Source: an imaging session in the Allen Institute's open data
# Inhibitory neurons of visual cortex pulse at 4 Hz and turn down for fast gratings in a still mouse

A strong moving pattern might be expected to recruit the inhibitory neurons of visual cortex. In this mouse, fast ones mostly did the opposite. Stripes drifting at 8 cycles per second lowered the activity of 86% of the interneurons in the upper layers, while a small, tightly coordinated group below 200 µm rose steeply. On about half of all presentations, the inhibitory network also broke into a shared rhythm of about four beats per second. The stimulus shifted the pace of that rhythm, and two of the four stripe orientations set it off nearly twice as often as the other two.

## The cells and the experiment

Cortical interneurons release GABA onto excitatory cells and onto one another. Other work divides them into a few families. Parvalbumin (PV) cells provide fast inhibition near the cell body. Somatostatin (SST) cells inhibit dendrites and other interneurons. VIP cells inhibit SST cells, and neurogliaform cells and their relatives populate layer 1. Because the families inhibit each other, driving one can quiet the rest.

Here all families could carry the calcium indicator jGCaMP8s, so every family name given to a recorded cell below is a guess. The Allen Institute imaged a 400 µm wide column of primary visual cortex in a five-month-old male, at eight depths from 44 to 334 µm. Each depth was imaged 9.5 times a second, in a staggered order that sampled the network as a whole 38 times a second. The column held 561 cell bodies, not counting likely duplicates. Activity is given as ΔF/F, the percentage change in fluorescence. The mesh of axons and dendrites between the cells, called neuropil, is also inhibitory in this mouse.

The mouse had no task. For an hour it watched 1,094 drifting gratings, each lasting 2 s and followed by 1 s of grey. They moved in eight directions. Some blocks varied contrast from 5 to 80% at a drift rate of 1 Hz, and others varied drift rate from 1 to 15 Hz at 80% contrast. Six minutes of grey screen divided the session into matching halves. The mouse never ran. It fidgeted now and then, moving its wheel a net 67 cm in the hour.

The logged grating times ran 20 s early and were realigned. The log also gave only a code for each grating. The responses support the contrasts and drift rates assigned here. They also support the order of the directions, because slow stripes sent a faint wave across the neuropil whose heading turned step by step around the circle. Which stripes were vertical and horizontal is an assumption.

## 1. Nearly every interneuron joins a 4 Hz rhythm

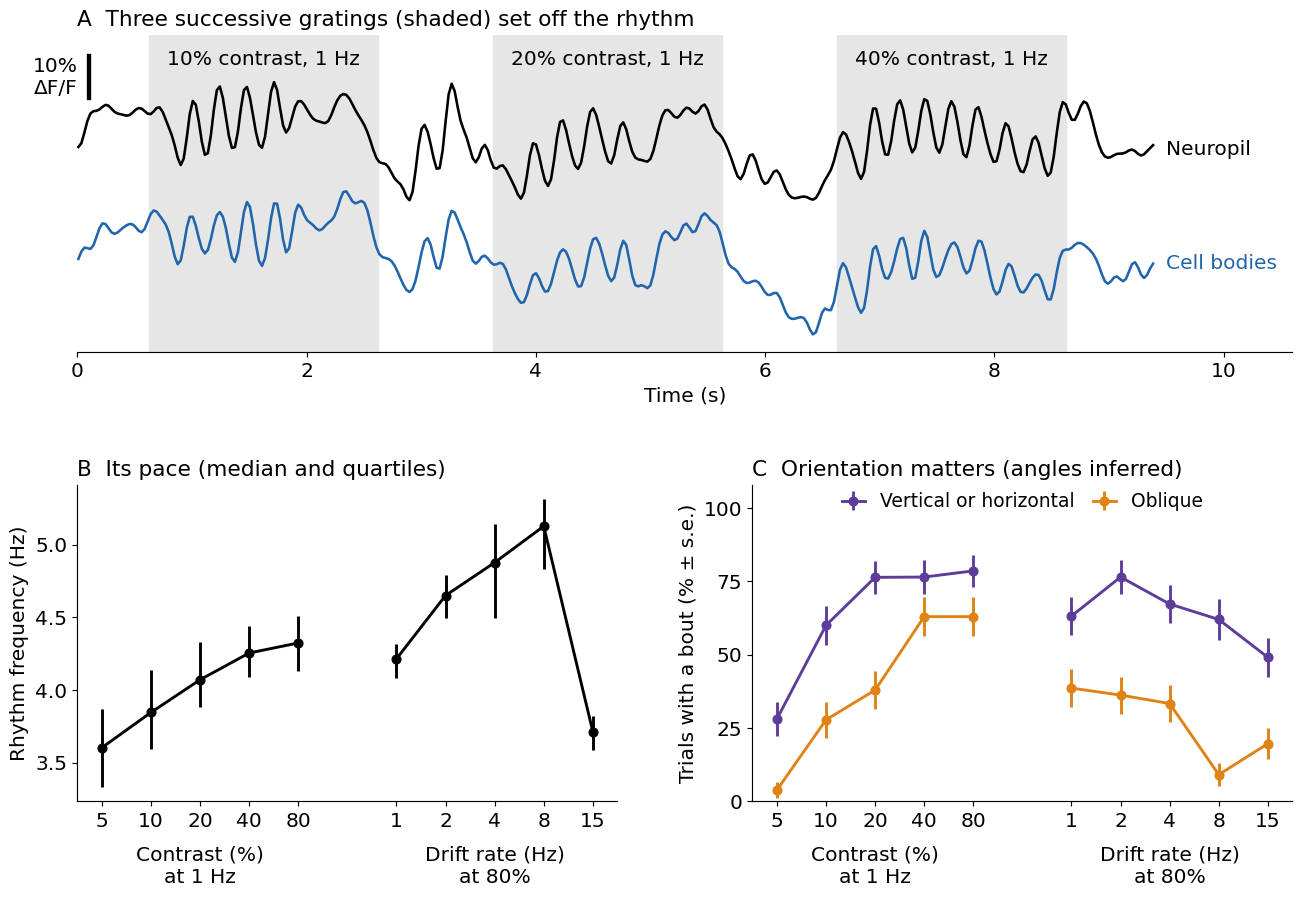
The network produced 653 bouts of oscillation, each with at least three successive beats (panel A). A typical bout ran at 4.1 Hz, lasted a second, and swung the neuropil's brightness by about 10%. Bouts came 11 times a minute during the grating blocks and twice a minute on the long grey screen. They accompanied 48% of gratings, and about a third began within 0.4 s of a grating's appearance.

Of the 561 cells, 542 rose and fell in phase with the rhythm. Even with the whole of the surrounding neuropil signal subtracted, which removes about four-fifths of the raw swing, 469 still did. All eight depths peaked within about 15 ms of each other, and cells below 200 µm swung more widely than those above.

Breathing can shake the brain at a similar rate, but shaking fits poorly. A shift in focus brightens some cells and dims others. Yet cells that brightened as the focus drifted by 10–12 µm during the session beat in the same phase as cells that dimmed. Body movement also went with fewer bouts: they occurred on about a quarter of the most restless trials and 53% of the stillest.

Electrical recordings have described a visually evoked 3–5 Hz oscillation that makes mouse cortical neurons less responsive (Einstein et al., 2017). It has been tied to the loop between thalamus and cortex (Nestvogel and McCormick, 2022), although its origin is debated. This is probably the same rhythm. Since almost no interneurons moved against the beat, they seem to be following a common wave of excitation rather than taking turns. Familiar stimuli strengthen a similar oscillation (Gao et al., 2021), but one session cannot show whether experience contributed here.

## 2. The stimulus sets the rhythm's pace and its likelihood

The rhythm sped up steadily with contrast, from 3.6 Hz at 5% to 4.3 Hz at 80% (panel B). It also sped up with drift rate, from 4.2 Hz for the slowest gratings to 5.1 Hz for 8 Hz gratings, then dropped to 3.7 Hz for the fastest. The two halves of the session gave the same values to within 0.15 Hz. An eightfold change in drift rate thus changed the pace by only about a fifth, and a 4 Hz grating produced a 4.9 Hz rhythm. The circuit keeps its own time.

A plausible mechanism is that each beat is followed by a pause, which stronger input cuts short. On that view, 15 Hz gratings are too fast to drive the pathway well. Alternatively, the circuit may catch every fourth cycle of them.

Orientation had an unexpectedly large effect (panel C). Two orientations at right angles, most likely vertical and horizontal, set off a bout on 63% of trials. The two obliques did so on 33%. Each of the four directions in the first set (59–71%) beat each of the four in the second (27–43%). The gap appeared in all four blocks and remained when the mouse was motionless. At 10% contrast the two sets evoked about the same mean activity, yet produced bouts on 60% and 28% of trials.

Mouse visual cortex has more neurons tuned to vertical and horizontal than to obliques (Roth et al., 2012). A larger synchronous volley from such cells might more readily start the oscillation. Eye movements, or stripes lining up with the screen's edges, could also contribute, and neither was measured.

## 3. Fast gratings turn most of the inhibitory network down

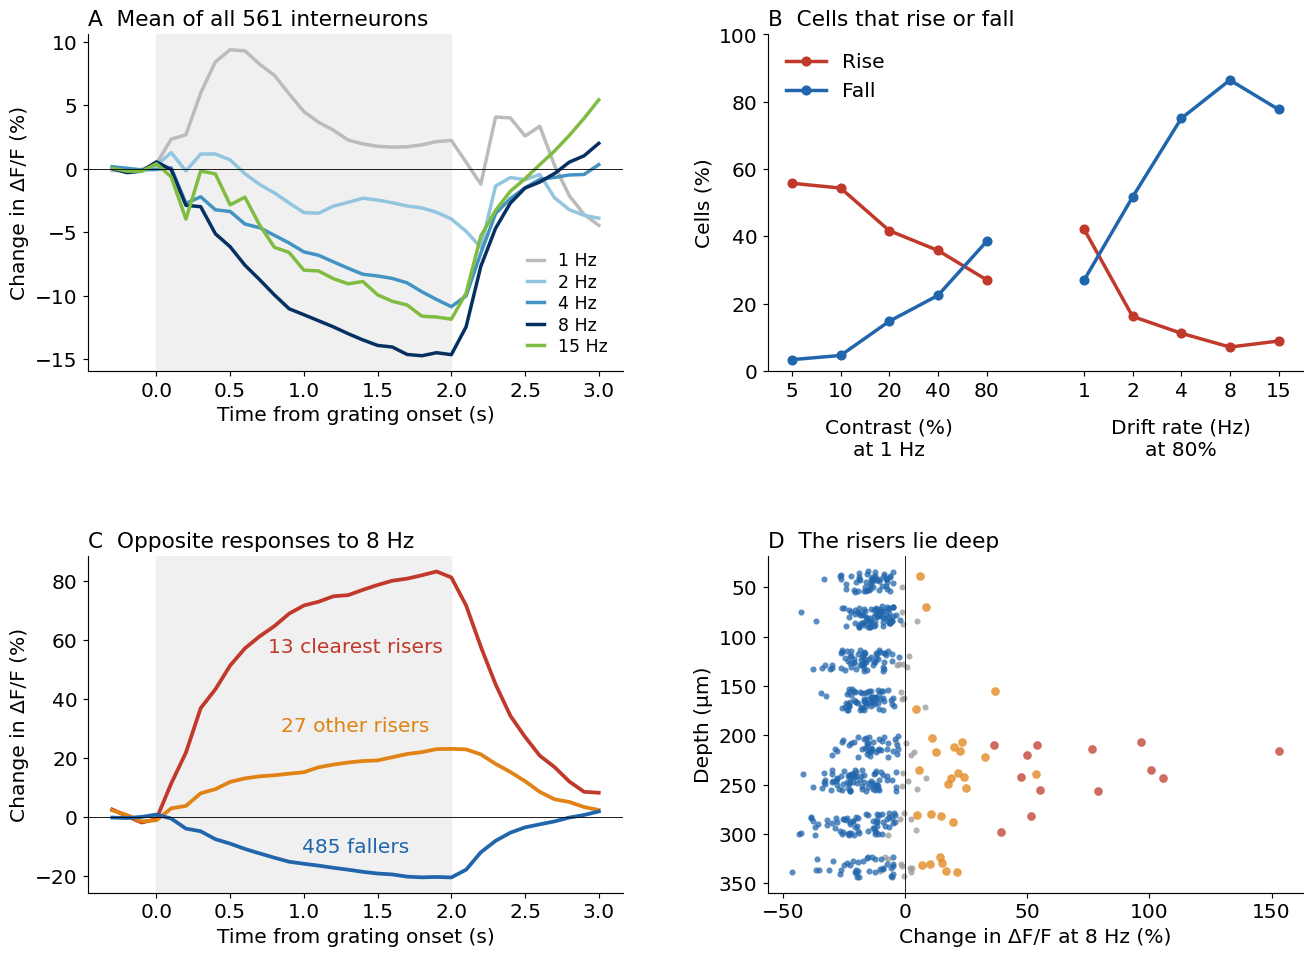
At high contrast, the share of cells that fell below their level just before the grating grew from 27% at 1 Hz to 52% at 2 Hz, 75% at 4 Hz and 86% at 8 Hz. It eased to 78% at 15 Hz (panels A and B). These shares depend on the starting level: the same 1 Hz grating lowered 39% of cells in the contrast blocks, where activity between gratings was higher. At 8 Hz the population mean dropped by 12% ΔF/F, and it dropped on 99 of 105 presentations. The falling cells were halfway down after 0.56 s and halfway back within 0.3 s of the grating's end. The indicator's own decay lengthens the first of these times.

The drop was the same size in both halves of the session and nearly the same when the mouse was motionless. It occurred on trials without the rhythm, and 80% of cells still showed it with the neuropil fully subtracted. Nor was it only the fading of a response to the previous grating, since 83% of cells sank below their level on the long grey screen. The neuropil itself dimmed by 8%, which suggests that inhibitory axons and dendrites quietened along with the cell bodies.

Strong gratings are known to suppress VIP cells (Millman et al., 2020). Suppression this widespread is more surprising, because PV and SST cells that respond to gratings have been reported to be almost always excited, though by brief gratings drifting at only 2 Hz (Bugeon et al., 2022). With 86% of cells falling, it probably extends beyond VIP cells. One explanation is that fast gratings quiet the local excitatory cells, so that most interneurons lose their drive. Another is that a few interneurons inhibit all the others.

## 4. A small, deep group does the opposite

Forty cells rose during 8 Hz gratings (panels C and D). They made up 13% of the cells below 200 µm and only 1.4% of those above. Risers picked out in one half of the session nearly all rose in the other. Their exact number is uncertain, because subtracting a dimming neuropil can make a steady cell seem to brighten. Thirteen rose with no subtraction at all, and they all lay between 212 and 290 µm.

These 13 climbed by 73% ΔF/F on average, reached half their final level in 0.37 s, and kept climbing for almost the whole grating. They responded more as contrast grew, rose for every direction, and were quietest on the long grey screen. They also fluctuated as a unit. Across repeats of the same grating in the motionless mouse, their pairwise correlation was 0.67, against 0.20 for random groups from the same depths and 0.01 with the falling cells. They were typically 190 µm apart and just as correlated across different depths, so shared light does not explain this.

SST cells are known to prefer high contrast and to be weakly selective for direction (Millman et al., 2020), which makes them the best guess for this group. Do these cells silence the majority? Across gratings, the more the 13 rose, the lower the majority sank (correlation −0.76). But this came entirely from contrast and drift rate, which both groups could be following independently. Among gratings that differed only in direction there was no relation (0.01). Single trials are also mixed. For fast gratings in the motionless mouse the two groups' levels were opposed (−0.36), but their changes from the moment before the grating were unrelated (−0.02). Over all trials they tended to move together (+0.28). The group is a candidate source of the suppression, and no more than that.

## 5. A liking for faint gratings is partly release from suppression

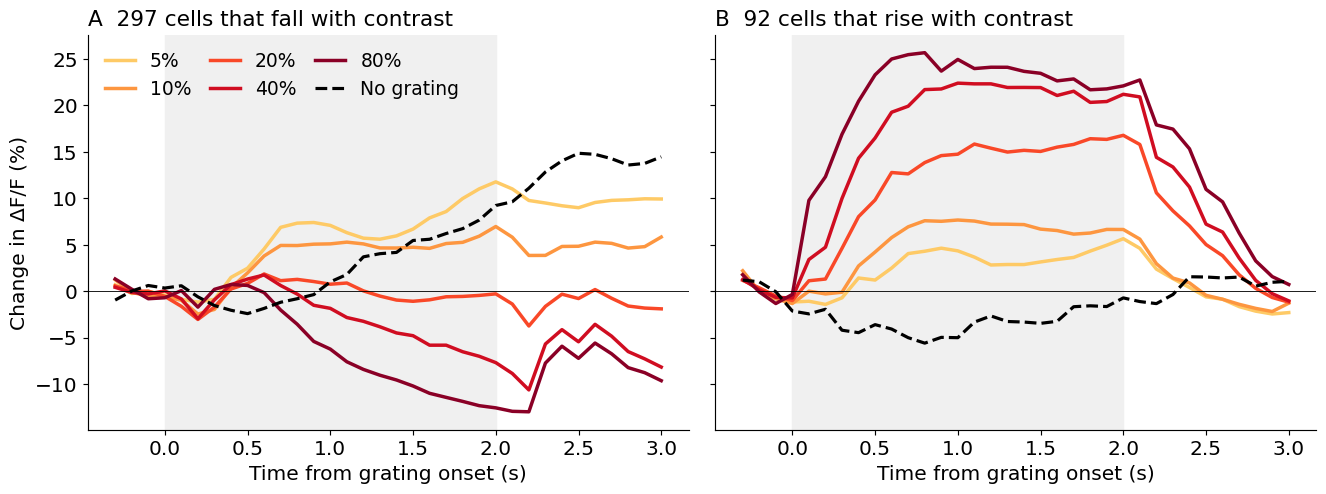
With slow gratings, 297 cells (53%) responded less as contrast rose, and 92 (16%) responded more. The first kind made up 63% of cells above 200 µm and 42% below. The second kind went from 8% to 24%. Each cell's dependence on contrast was very similar in the two halves of the session (correlation 0.90 across cells). This resembles the known opposition between VIP cells, which favour low contrast, and SST cells (Millman et al., 2020). The match is imperfect, however: half of the 92 cells that rose with contrast were suppressed by 8 Hz gratings.

The first group seemed to be excited by 5% gratings, rising by 7% ΔF/F. But the rise depended on what came before: it was 19% after an 80% grating and under 5% after another faint one. The sequence also held occasional slots with no grating, and in these the same cells climbed too, later and by 3% on average (dashed line, panel A). Thirteen such slots are too few to say how much a faint grating adds. On average, faint gratings brought these cells only to about the level they held on the long grey screen. In the drift-rate blocks, where suppression was deeper, 11 empty slots raised the whole population by 16%, four times as much as the most effective drift rate did.

These interneurons therefore appear to be active by default, held down by strong patterns, and slow to recover fully. One second of grey is too short for that recovery. Some of what looks like a response to a faint grating is the cell returning to its resting level.

## 6. Fidgeting and the rhythm favour different cells

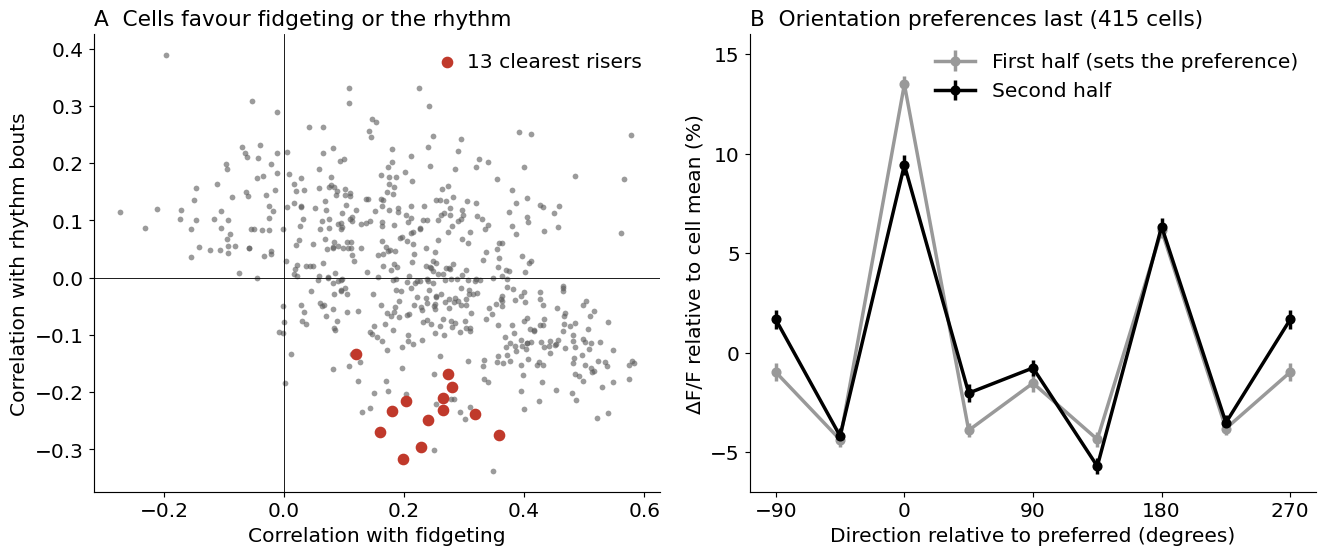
Small movements came with large changes: on the most restless trials the population stood about 20% ΔF/F higher than on still ones. Fidgeting went with higher activity in 83% of cells and lower activity in 6%, and the typical effect was similar at every depth. One fluctuation shared by nearly all cells accounted for 32% of the variability between repeats of the same grating (23% with the neuropil fully subtracted), against 0.5% expected by chance, and it tracked fidgeting (correlation 0.60). Neighbouring cells were only slightly more correlated (0.32) than cells over 300 µm apart (0.27), which points to a diffuse input.

A second fluctuation, worth 10% of the variability, pushed half the cells up and half down, and it tracked the strength of the rhythm (also 0.60). Thus cells that shared the same beat differed in how a bout changed their average activity. For identical gratings in the motionless mouse, bouts raised 185 cells and lowered 148, leaving the population mean unchanged. The cells most excited by fidgeting tended to be those lowered in bouts (rank correlation −0.46; panel A). The relation held when movement was taken only from the grey period (−0.38). The 13 clearest risers were among the cells most strongly lowered.

Bugeon et al. (2022) found a similar axis in molecularly identified cells. Putative PV basket cells were most active in oscillating states, while most VIP cells and one type of SST cell were most active during running. The present mouse shows such an axis without running at all. Arousal signals such as acetylcholine are a likely cause, though no pupil record was available to check this.

## 7. Weak preferences add up to a stable orientation signal

Almost no cell ignored the screen. Only 3 of 561 showed no detectable response to any grating, and all three were about as dim as their surroundings. Truly silent cells may have been invisible.

In 84% of cells the response depended on the grating's direction, but weakly: direction explained a median 9% of a tuned cell's variation from trial to trial. Of 415 cells tuned in the first half, 62% kept the same best orientation in the second, where chance is 25% (panel B). Random divisions of the trials gave 72%, so most changes reflect noise and a smaller part reflects drift in the cells or the focus. Only 37% kept the same best direction.

Together the cells were precise. Their pattern in one half of the session identified the direction of 89% of strong, slow gratings in the other half, where chance is 12.5%. It identified the orientation on 437 of 438 trials. Direction could still be read on 68% of trials with 8 Hz gratings, when most cells were suppressed, and on 41% at 5% contrast. The rhythm barely interfered, with 87% correct on trials with a bout and 91% on those without.

The average tuning curve has an odd zigzag, with more response at right angles to the preferred orientation than at 45°. About 43% of the repeatable tuning was simply a preference for the presumed vertical and horizontal over oblique, or the reverse. Cells that favoured vertical and horizontal were largely those that bouts excite (rank correlation 0.67). Part of an interneuron's apparent orientation preference may therefore be a preference for the network state that the orientation brings on. It seems to be the smaller part, since this bias kept 85% of its size on trials without a bout and about 60% after allowing for the rhythm's strength. Tuning also remained just as common after allowing for bouts, movement and neuropil. A plausible source for the rest is small biases in the excitatory cells that feed each interneuron.

## What this session suggests

In this one quiet mouse, a grating did more to redistribute and time inhibition than to increase it. Strong, fast patterns shifted activity from a large, spontaneously active majority to a small, deep group, and many patterns made nearly all the cells pulse together. Whether excitatory cells ended up with more or less inhibition is unknown, because they were not recorded and a few very active interneurons could outweigh many quiet ones. Running could also change the picture. Identifying the deep risers, and silencing them during fast gratings, would test whether they turn the rest of the network down.

